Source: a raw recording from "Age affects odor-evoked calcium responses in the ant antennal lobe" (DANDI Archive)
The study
The authors image the antennal lobe of living clonal raider ants (Ooceraea biroi) during odour delivery, asking whether odour coding differs between young, nurse-like ants (about two weeks old) and older, forager-like ants (about two months old). Five general odorants, two alarm pheromones and the paraffin oil solvent were used, with odours at 3% or 48%.

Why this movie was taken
It is one of many recordings across ants, ages and odours, not selected for its content. A 15-day-old worker receives 3% propionic acid, a general odorant, triggered from 2.4 to 7.4 s. GCaMP6s (brighter when calcium rises) is in Orco-positive olfactory sensory axons in the glomeruli. Right antennal lobe, two-photon; up is lateral, right is anterior. Top row: mean of 4 planes 25-70 µm deep; bottom: mean of 4 planes 85-130 µm deep; glomeruli elsewhere are missed. Left: fluorescence, contrast set separately per row. Right: dF/F against the first 3 volumes (dark grey no change, brighter a rise, black a fall). 40 volumes, 1.21 s apart, 0-47.18 s; 0.385 µm per pixel. Planes were aligned in x and y only, so depth shifts can cause flicker or mottling; bleaching is uncorrected.

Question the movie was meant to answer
Does calcium in the glomeruli change around the odour delivery and, if so, where, when and for how long?

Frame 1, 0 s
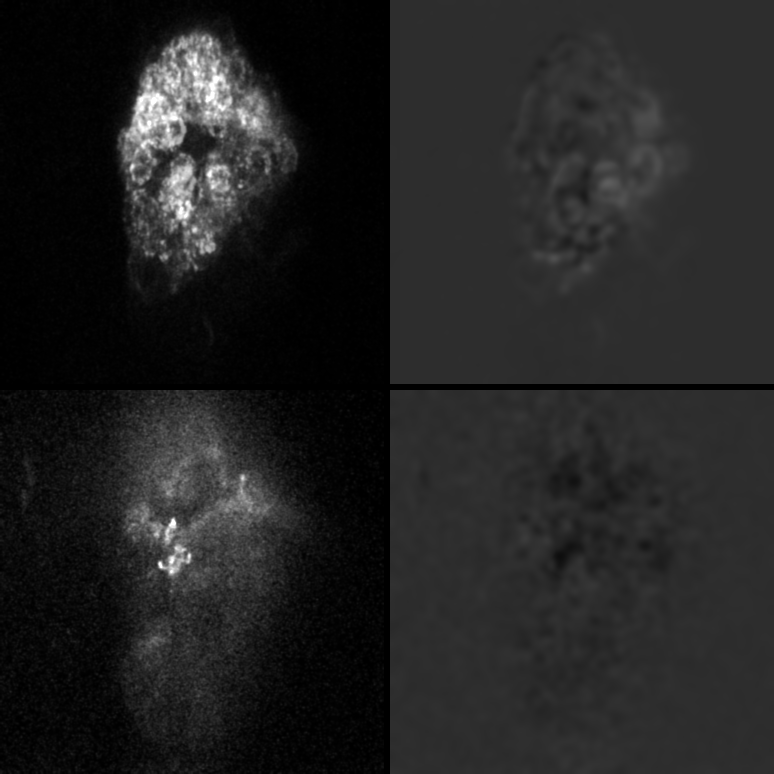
The olfactory sensory axons are at rest, about 2.4 s before the odour trigger. Each axon runs from a neuron in the antenna into the antennal lobe and ends in a glomerulus, where it contacts projection neurons and local interneurons. In insects generally, neurons sharing a receptor converge on one glomerulus, and clonal raider ants have roughly 500. Odorant binding opens receptor channels built with the co-receptor Orco. The resulting spikes let calcium into the terminals, driving transmitter release and brightening GCaMP6s, so the signal here reports the lobe's input rather than its output.

In the shallow planes, labelled terminals fill a densely packed lobe. Several glomeruli appear as rings with dim centres, probably because the sensory endings concentrate in the rind. The dark gap among them is probably tract or neuropil lacking these axons. Deeper planes show sparser, diffuse label with one compact bright cluster; resting brightness reflects sensor amount as well as calcium, so it does not show that this cluster is active.

The faint dF/F rims and mottling fit slight tissue movement around a baseline that includes this volume. The test is whether 3% propionic acid, a small carboxylic acid, recruits a few glomeruli, many, or none visible in these planes.

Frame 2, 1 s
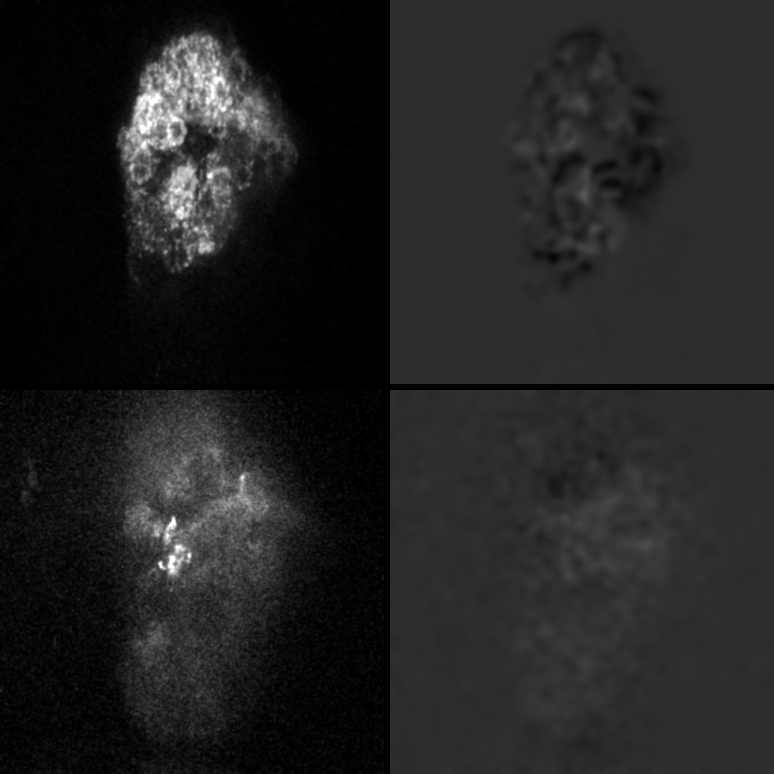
The sensory axons are still unstimulated, about 1.2 s before the odour trigger, and nothing here reads as a calcium response. What changed is probably the brain's position: the anterior glomeruli and the medial edge of the shallow lobe swap faint bright dF/F rims for dark ones, and one anterior glomerulus loses its crisp ring outline. Calcium entering a glomerulus's terminals should brighten it without redrawing its outline, whereas a small depth shift cuts each rind at a new level. In a living ant, muscle contraction or haemolymph pumping could move the brain this way, though neither is visible.

The deeper planes go from slightly below baseline to slightly above, diffusely and with no glomerulus standing out. Because these volumes help define the baseline, opposite deviations are partly built in. This sets a practical threshold: an odour response should fill a glomerulus, keep its outline, and outlast this one-volume flicker.

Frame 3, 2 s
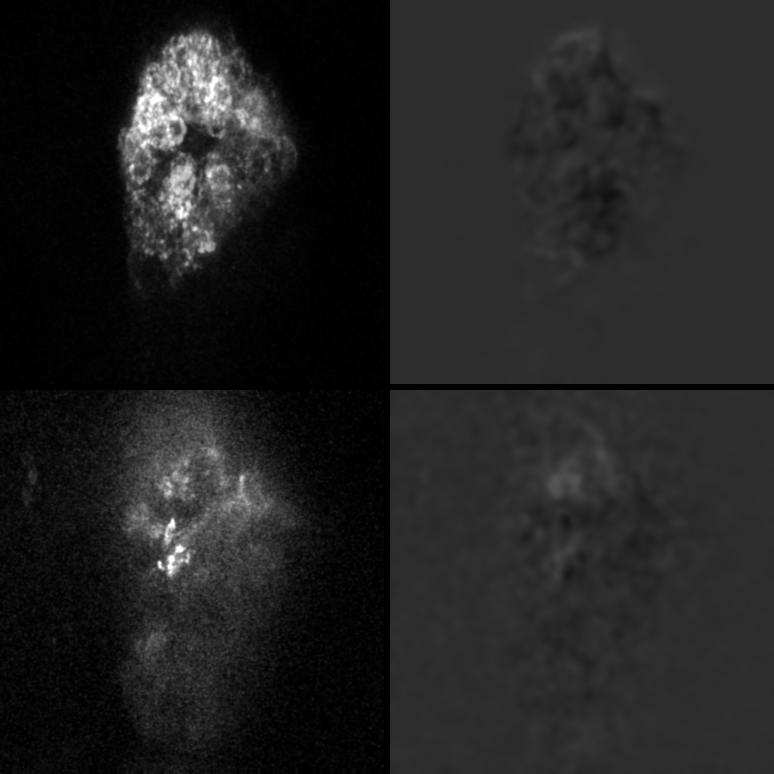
The sensory terminals show no convincing odour response yet. This volume begins at about 2.4 s, just as the trigger fires, and odour must still travel to the antenna, bind receptors and drive spikes before calcium can rise in the glomeruli.

The best candidate is a small lateral group of terminals in the deeper planes, which goes from slightly below baseline to slightly above. However, these endings also gain a sharp, clumpy texture, while the neighbouring bright cluster changes shape. In the shallow planes, an anterior glomerulus regains its ring, faint new outlines appear at the medial-posterior edge, and several patches dim. Together these changes suggest that the brain shifted in depth again, bringing different terminals into the planes.

An early calcium rise in the lateral group cannot be excluded. Because this volume is part of the baseline, such a rise would make later responses there look smaller. A real response should persist and grow in place.

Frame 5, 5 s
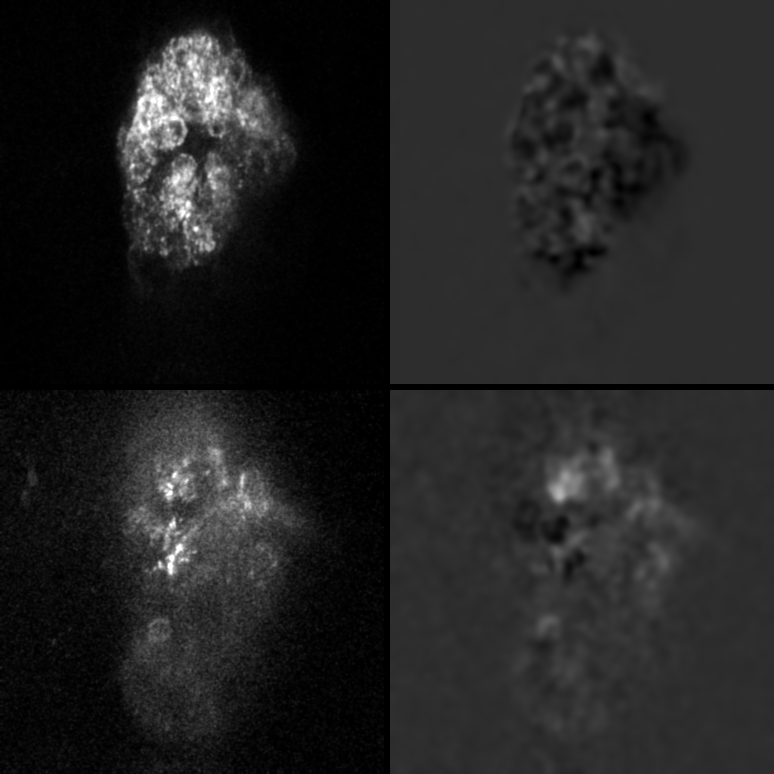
The lateral group of sensory terminals in the deeper planes stands out most, at about 40% above baseline at 3.6 s and over 50% at 4.8 s with the trigger on, but it probably rises too early to be an odour response. Odour must still reach the antenna: in an older ant of this study given 48% 3-hexanone with the same trigger timing, glomeruli stay near baseline until about 6 s and are clearly up only at 7.3 s. In a second propionic acid trial of this ant, the same terminals flicker, high at 3.6 s and much lower at 4.8 s, which suits movement better than calcium entering under steady drive. An early response in one or a few neighbouring glomeruli cannot be excluded, because delivery may differ between ants.

Movement is substantial, especially by 4.8 s. The compact bright cluster is redrawn and its lateral part dims, ring outlines appear in a medial-posterior and an anterior glomerulus, and the shallow lobe dims in patches, most along its anterior-medial and medial edges. Shallower tissue probably moved into the deeper planes, so these gains and losses are poor evidence of excitation or inhibition. No shallow glomerulus convincingly fills with calcium.

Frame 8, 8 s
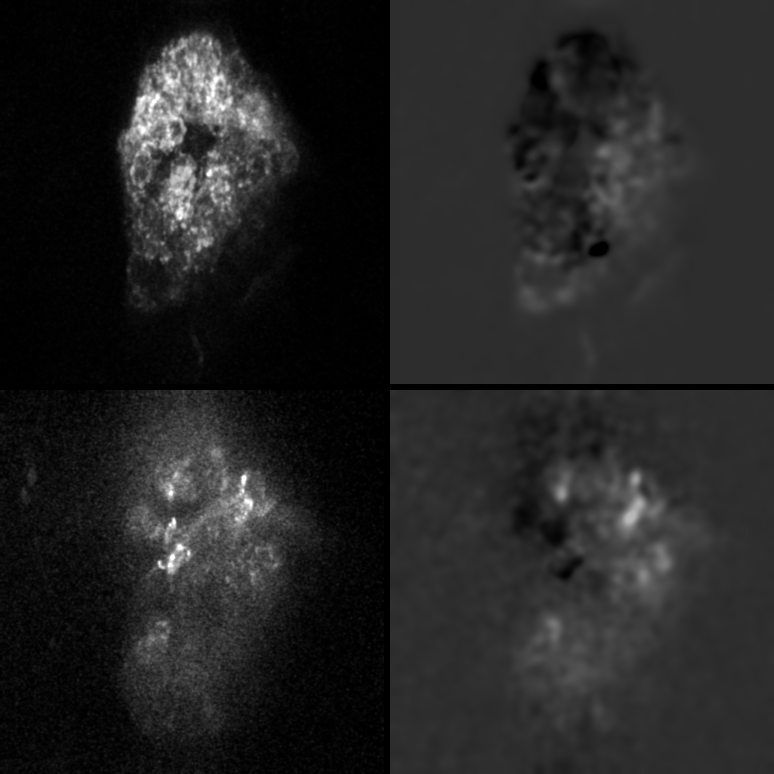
The case for an odour response in the deeper lateral terminals has weakened. Their dF/F collapses nearly to baseline at 6.1 s, while the odour trigger is still on, then partly returns at 7.3 s and persists, narrower, at 8.5 s. Calcium driven by continuous propionic acid should rise and decay more smoothly, although adaptation or uneven delivery could add dips. The earlier persistence now looks more like successive tissue positions than sustained input.

About 1 s after the trigger ends, the lobe makes its largest shift so far. A faint rim of terminals appears beyond the shallow lobe's medial-posterior end, thin strands (perhaps tracheae) appear outside it, and the anterior side brightens as if the lobe tilted. Two other trials of this ant, one with alarm pheromone, show a similar anterior-medial brightening at this time, so the movement itself may be a reaction to the stimulus. Anterior terminals in the deeper planes brighten most, but they also sharpen into compact clumps, so newly sampled axons are likelier than an odour or offset response.

The shallow posterior glomeruli behave differently: they dim a little more in each volume, to about 11% below baseline at 8.5 s, with outlines kept. So gradual a loss is not part of the sudden tilt; bleaching or falling terminal calcium could cause it.

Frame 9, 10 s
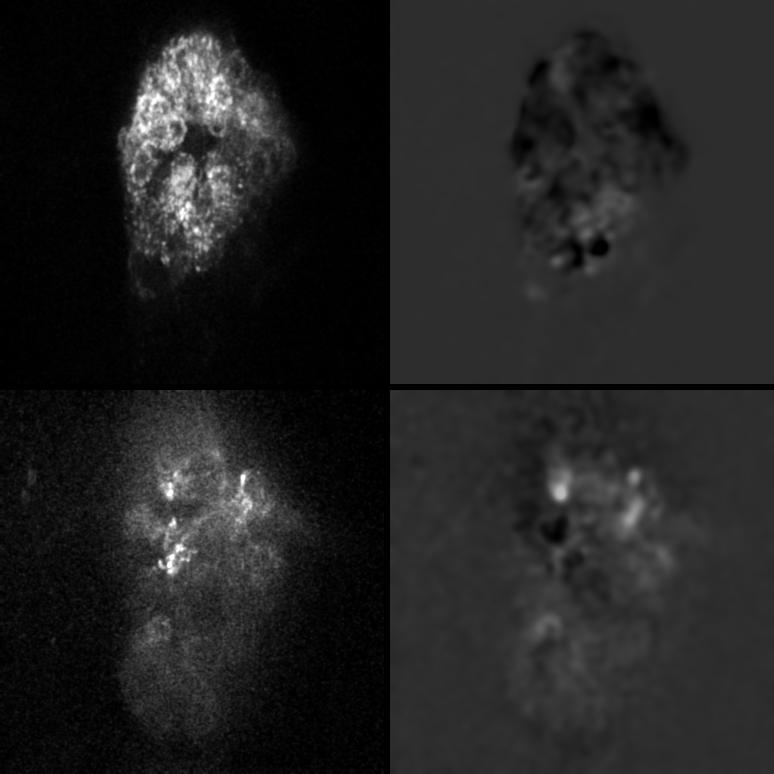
The lobe is swinging partly back from its large shift, about 2.3 s after the trigger ended. On the shallow lobe's anterior flank, dF/F flips from above to below baseline in one volume, while the strands outside vanish and the medial-posterior rim fades. So broad and fast a reversal fits tissue leaving the planes better than calcium clearance or inhibition.

In the deeper planes, the lateral terminals brighten again into a compact spot, while the lateral part of the neighbouring bright cluster stays dimmed. Brightness at this time does not by itself count against odour: in the 3-hexanone recording, glomeruli are close to their peak about 2 s after the trigger ends. What counts against it is that the signal had nearly vanished at 6.1 s, when odour should have been arriving, and now returns in a different, sharper form. A delayed propionic acid response remains possible. The anterior terminals weaken but keep their clumped shape, so a small, decaying response cannot be ruled out there either. Both groups would be more convincing if they returned to baseline while staying in focus.

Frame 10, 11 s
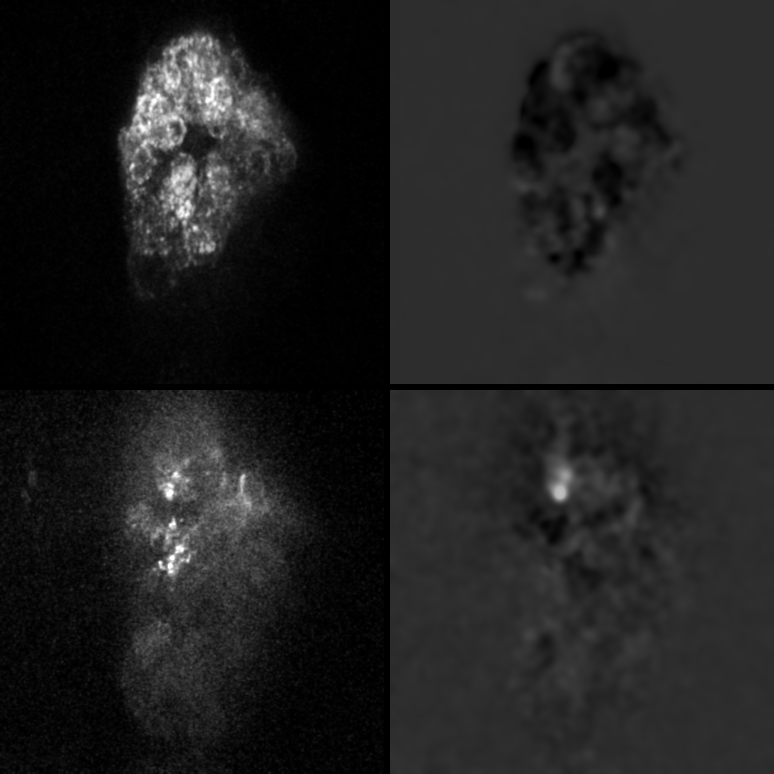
The anterior terminals in the deeper planes drop back to baseline, about 3.5 s after the odour trigger ended, but this is not a clean offset. Calcium clearance could dim GCaMP6s over a second or so, yet these terminals also change form, from several clumps to one thin strand. The medial glomerulus loses its rim in the same volume, and the anterior-medial shallow lobe flips from above to below baseline as its edge recedes. Changes this widespread fit the brain still moving in depth, so the anterior signal was probably mostly newly sampled axons.

The shallow posterior glomeruli keep dimming, now about 17% below baseline, and have fallen steadily through the lobe's swing out and back. Their outlines survive, so less calcium in these terminals is a live alternative to movement.

The lateral terminals hold their compact spot and spread slightly laterally. Sustained calcium from late or lingering propionic acid is possible, but the lateral part of the compact cluster beside them stays dim, and such a bright-dark pair could simply mark axons displaced from their baseline position. A gradual fade of the spot with its clumps unchanged would favour calcium.

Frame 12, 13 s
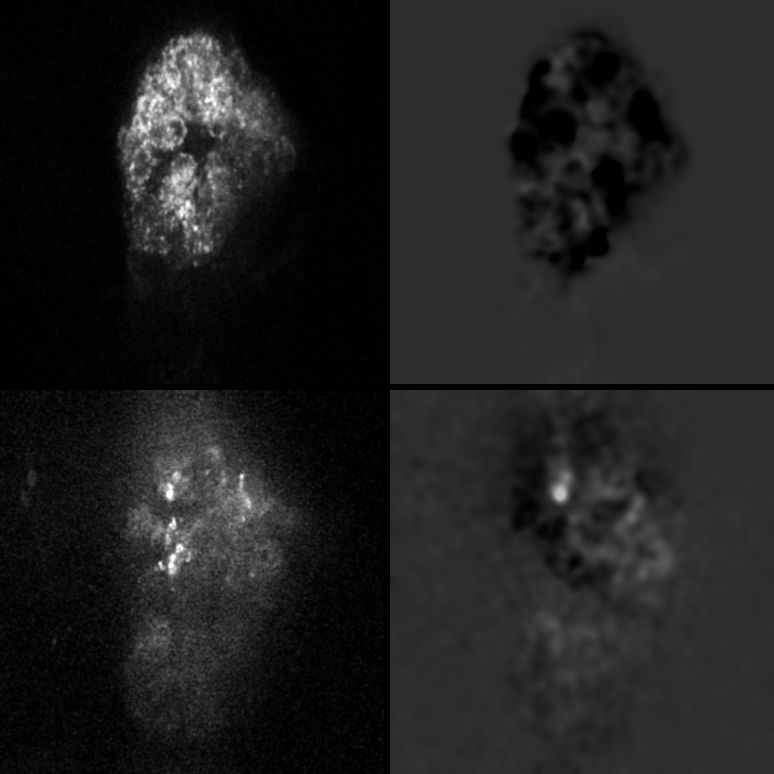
The shallow terminals dim across most of the lobe, nearly 6 s after the trigger ended. Mean shallow fluorescence sinks from about 12% below baseline at 10.9 s to 17 and 18% at 12.1 and 13.3 s, with losses in the lateral and posterior glomeruli as well as anteriorly. Bleaching should be fastest at the start, whereas this loss steepened after about 8.5 s. Deeper tissue shows no matching gain at 12.1 s, so simple sinking does not explain it; reduced firing or presynaptic inhibition by local interneurons could contribute.

Depth movement is superimposed. On the anterior-medial side, shallow glomeruli fall most, and at 13.3 s the deeper planes in the same region gain ring outlines and brighten. That opposite pairing fits glomeruli sinking from the upper planes into the lower ones, because inhibition would not draw new rings below.

The lateral terminals in the deeper planes hold their bright core through all three volumes, with similar clumps, while their lateral extension and neighbouring tissue dim at 13.3 s. Prolonged calcium from lingering propionic acid is possible, but a stably displaced bundle of bright axons remains likelier.

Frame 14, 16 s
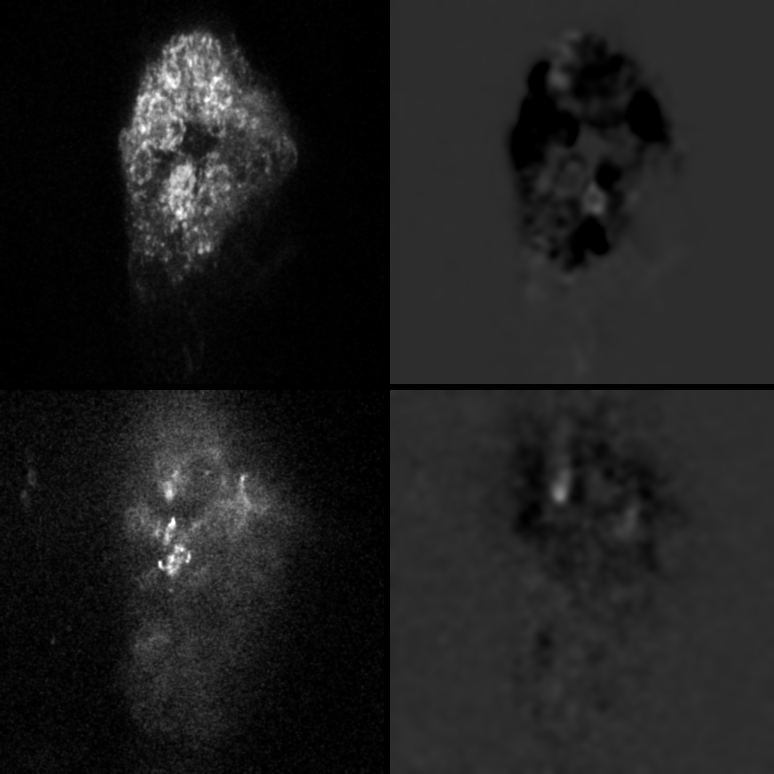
The posterior glomeruli of the shallow lobe continue their slow loss, to about 25% below baseline, as their dark patches merge. Displacement explains this poorly: these glomeruli keep recognisable outlines, lose signal steadily while the rest of the lobe rocks, and show no matching gain beneath them. A second propionic acid trial of this ant and one of another ant lose a similar amount here by this time; an alarm pheromone trial of this ant loses about half as much. A fall in terminal calcium, through suppressed firing or presynaptic inhibition, is therefore a serious candidate, though unproven without a solvent trial.

The anterior-medial glomeruli shift back out of the deeper planes: their ring outlines fade at 14.5 s, and by 15.7 s much of that region is slightly below baseline. In the shallow planes, tissue there partly recovers and a small glomerulus gains a hollow bright rim, as expected when a rind is cut at a new depth.

The deeper lateral terminals fade over these three volumes, about 8 s after the trigger ended. Slow clearance of propionic acid could produce such a tail, but their beaded clumps also blur into a streak, so axons slipping out of focus are likelier.

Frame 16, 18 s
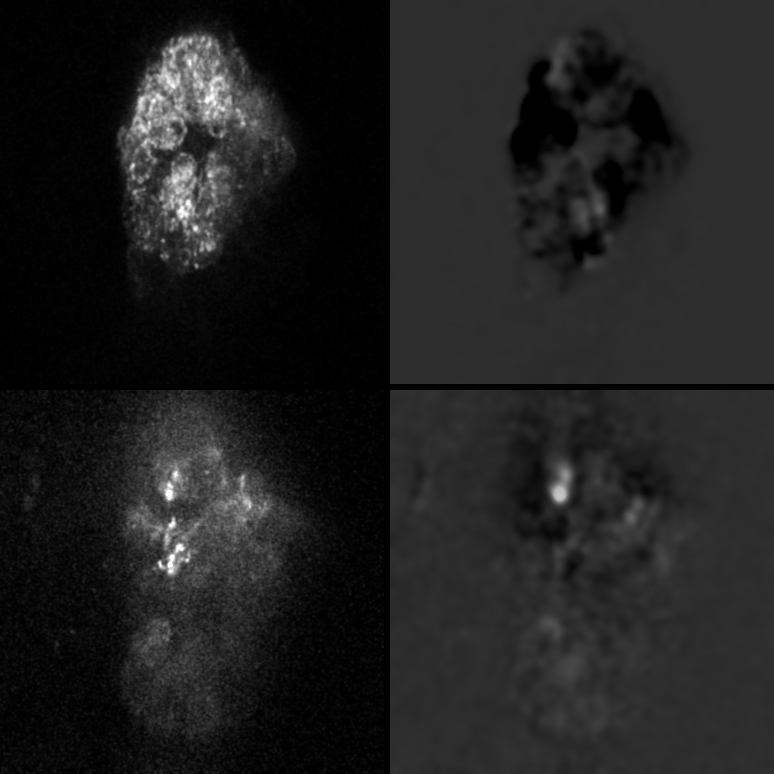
The lateral terminals in the deeper planes brighten again, stepwise at 16.9 and 18.2 s, more than 10 s after the odour trigger ended. This weakens the idea that their earlier fade was propionic acid slowly clearing, since a decaying tail should not rebound without a new stimulus. Their blurred streak also resolves back into beads as the signal grows, so the same axons probably came back into focus. A spontaneous burst of spikes in these axons could brighten them too, but would not explain the sharper form.

Other glomeruli change along with them. At 18.2 s a medial glomerulus in the deeper planes regains its outline and flips from below to slightly above baseline. In the shallow planes, the faint rim beyond the medial edge retreats and the anterior-medial flank darkens. Such scattered, simultaneous changes fit another depth shift or tilt. The shallow posterior flank takes little part: it holds nearly 30% below baseline with its glomerular outlines still recognisable. Its terminals are still in the planes but dimmer, which fits lowered calcium at least as well as displacement.

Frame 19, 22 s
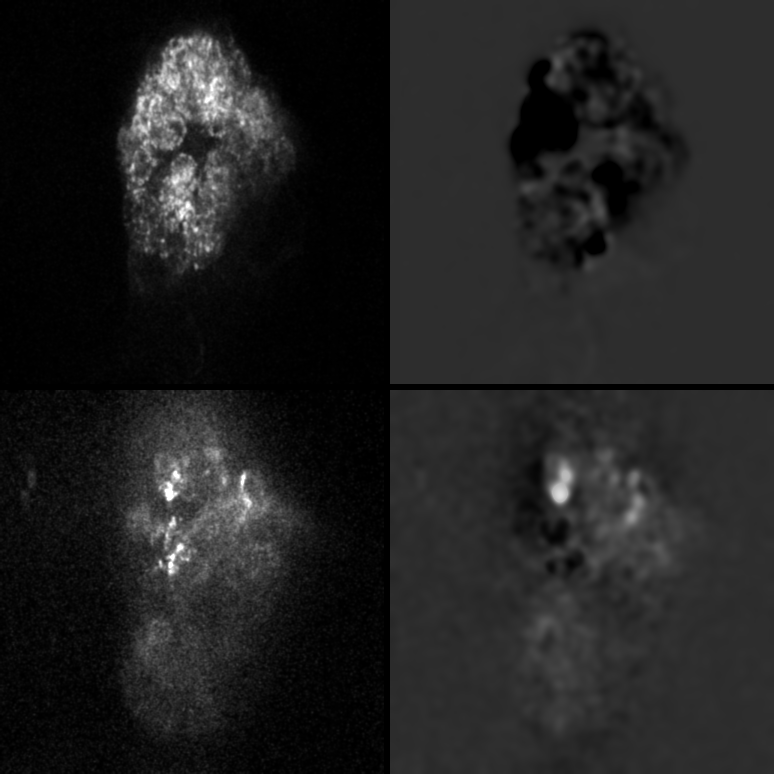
The lobe appears to move back toward a position it held about 1 s after odour offset, now more than 14 s after the trigger ended. At 21.8 s a faint curved strand reappears outside the lobe's medial end, shallow glomeruli on the anterior-lateral side regain about half of their lost signal, and anterior terminals in the deeper planes brighten into several spots. A similar deep brightening and strand appeared at 8.5 s, so their return without a new stimulus strengthens the view that the earlier anterior signal was mostly movement. The shallow anterior-medial glomeruli stay dim this time, so the match is only partial.

The deep anterior terminals brighten at 19.4 s, weaken at 20.6 s and return, while the deeper medial glomerulus loses its outline and then regains a faint ring. The lateral terminals stay bright throughout and broaden slightly at 21.8 s, keeping their two-bead core. They are now brighter than at 18.2 s, further weakening the idea of a decaying propionic acid response.

The posterior flank reaches about a third below baseline by 21.8 s, still falling smoothly while the lobe moves.

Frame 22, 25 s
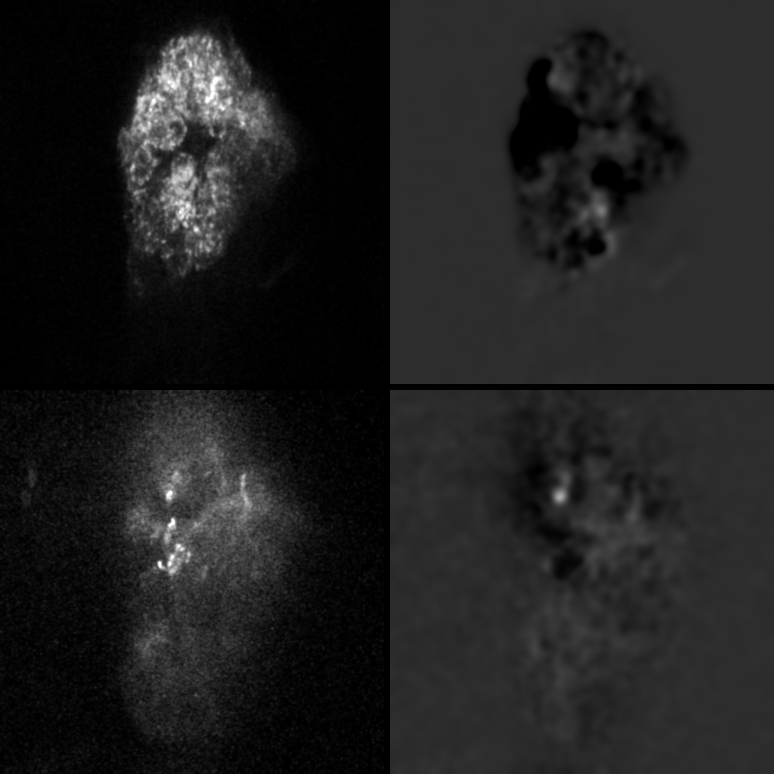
The lateral terminals in the deeper planes peak at 23.0 s, at about twice their baseline signal, then lose most of it in one step between 24.2 and 25.4 s, about 18 s after the odour trigger ended. Propionic acid clearing from the antenna should give a gradual decline. The two beads shrink to one small spot and a fainter neighbour in the same places, so the end of a spontaneous bout of firing is possible. However, the nearby bright cluster is redrawn in the same volume, with its dimmed parts changing shape, and tissue around the beads falls below baseline, so loss of focus is likelier.

The anterior terminals and medial glomerulus are bright at 23.0 s, as strands appear outside the shallow lobe, then fade towards baseline. In the shallow planes, a small medial patch stands well above baseline at 25.4 s, having been weaker in the two volumes before; it had also been bright at 20.6 s, so it comes and goes with the lobe's position. The posterior flank stays about 30% below baseline through these shifts.

